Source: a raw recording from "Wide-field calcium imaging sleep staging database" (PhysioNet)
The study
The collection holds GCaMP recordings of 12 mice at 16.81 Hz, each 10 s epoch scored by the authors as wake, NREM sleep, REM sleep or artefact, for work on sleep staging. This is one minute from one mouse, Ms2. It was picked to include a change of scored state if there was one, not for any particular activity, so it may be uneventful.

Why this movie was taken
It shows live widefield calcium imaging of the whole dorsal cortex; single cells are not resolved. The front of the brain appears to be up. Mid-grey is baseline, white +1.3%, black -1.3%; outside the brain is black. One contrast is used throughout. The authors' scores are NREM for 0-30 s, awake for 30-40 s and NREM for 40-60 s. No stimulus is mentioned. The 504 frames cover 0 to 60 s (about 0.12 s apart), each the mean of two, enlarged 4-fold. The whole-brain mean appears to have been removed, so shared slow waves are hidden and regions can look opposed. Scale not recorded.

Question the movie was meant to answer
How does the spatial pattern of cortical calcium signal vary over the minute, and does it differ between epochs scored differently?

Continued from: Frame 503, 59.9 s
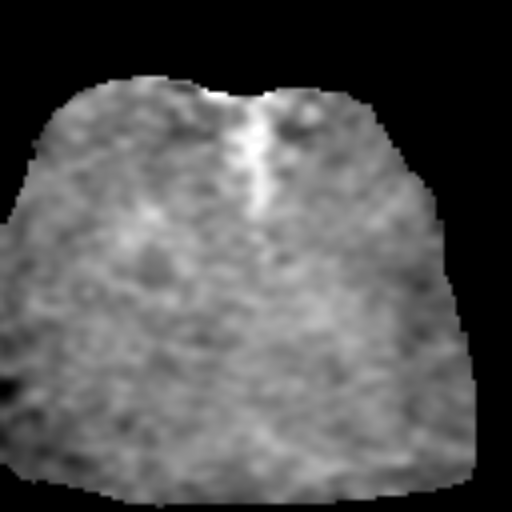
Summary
The GCaMP signal pools calcium from many cortical neurons and their neuropil. Callosal and thalamic links can recruit matching areas together, while local circuits can activate alone. In this mouse, relative activity repeatedly swung between frontal-sensorimotor and posterior cortex, usually within about a second or two. Parietal cortex rose on both sides at 4.3 s and medial frontal cortex at 5.1 s, and local sensorimotor events, probably up states, built and faded in one hemisphere at 13.4-15.7 s and 17.2-19.7 s. Paired somatosensory signals rose from 28.3 s, before the awake score, and a broad bilateral rise followed at 33.2 s. Abrupt disturbances at 12.4-13.4 s and 36.8-38.5 s probably reflect movement or vessels. Finer dark branches, as at 16.0-17.2 s, came back with several sensorimotor lows and are not single disturbances. After the return to NREM, sensorimotor lows at 45.2, 49.5, 50.9, 54.9 and 58.3 s alternated with rises, the broadest at 57.5 s. The two frontal spots lost most of their excess by about 27 s and had faded by 45-50 s, so they are not permanent surface marks.

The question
The movie answers this partly. The spatial pattern clearly varies: compare the one-sided focus at 14.3 s, near-evenness at 27.7 s and the sensorimotor low at 50.9 s. One feature does differ in this minute. Medial somatosensory cortex stood above visual cortex in every frame of the awake epoch, by about 0.6% on average, against 17-71% of frames in the NREM epochs. That lead ran unbroken from 27.8 to 44.4 s, starting 2 s before the awake score and ending 4 s after it; elsewhere it never lasted beyond 2.5 s. It agrees with work finding sensorimotor cortex more active in wake and NREM alternating between occipital-dominated and opposite patterns (PMC9653484). It is not a reliable marker, however. In two other recordings of this mouse, awake epochs ranged from the reverse contrast to a similar lead. Brief front-back contrasts and bilateral sensorimotor rises occurred under both scores. With one awake epoch, 10 s scoring, mean removal and vessel or movement signal, a link to state stays tentative. Shared slow waves could differ between states and remain invisible here.

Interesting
1. One hemisphere's sensorimotor cortex produced strong foci at 14.3 and 18.5 s, and again across the score change at 39.5-40.4 s, with little or partial response opposite. This could mean locally excitable circuits generating local slow waves, or drive from movement in the third case. Confidence is moderate that the events are neuronal and low on the cause. Test with bilateral electrodes, haemodynamic correction and callosal silencing.

2. Relative activity moved from sensorimotor to parietal and then visual cortex at 57.5-58.1 s, and from medial somatosensory to posterior cortex at 48.4-49.1 s. This could be a backward-travelling slow wave or staggered local decay. The posterior edge is poor evidence, because it mirrored sensorimotor cortex throughout (correlation about -0.8, no lag), as mean removal would cause. Confidence is low to moderate. Test with faster imaging, the global mean retained, and phase analysis across many events.

3. Abrupt disturbances with similar layouts occurred in NREM (12.4 s) and twice in wake (36.9 and 37.7 s). The first could be a twitch or brief arousal missed by 10 s scoring; a strong one-sided sensorimotor focus grew within about 2 s after both episodes. Confidence is moderate for movement or vessel change and low for arousal. Test with EMG, EEG, pupil video and a calcium-independent reflectance channel.

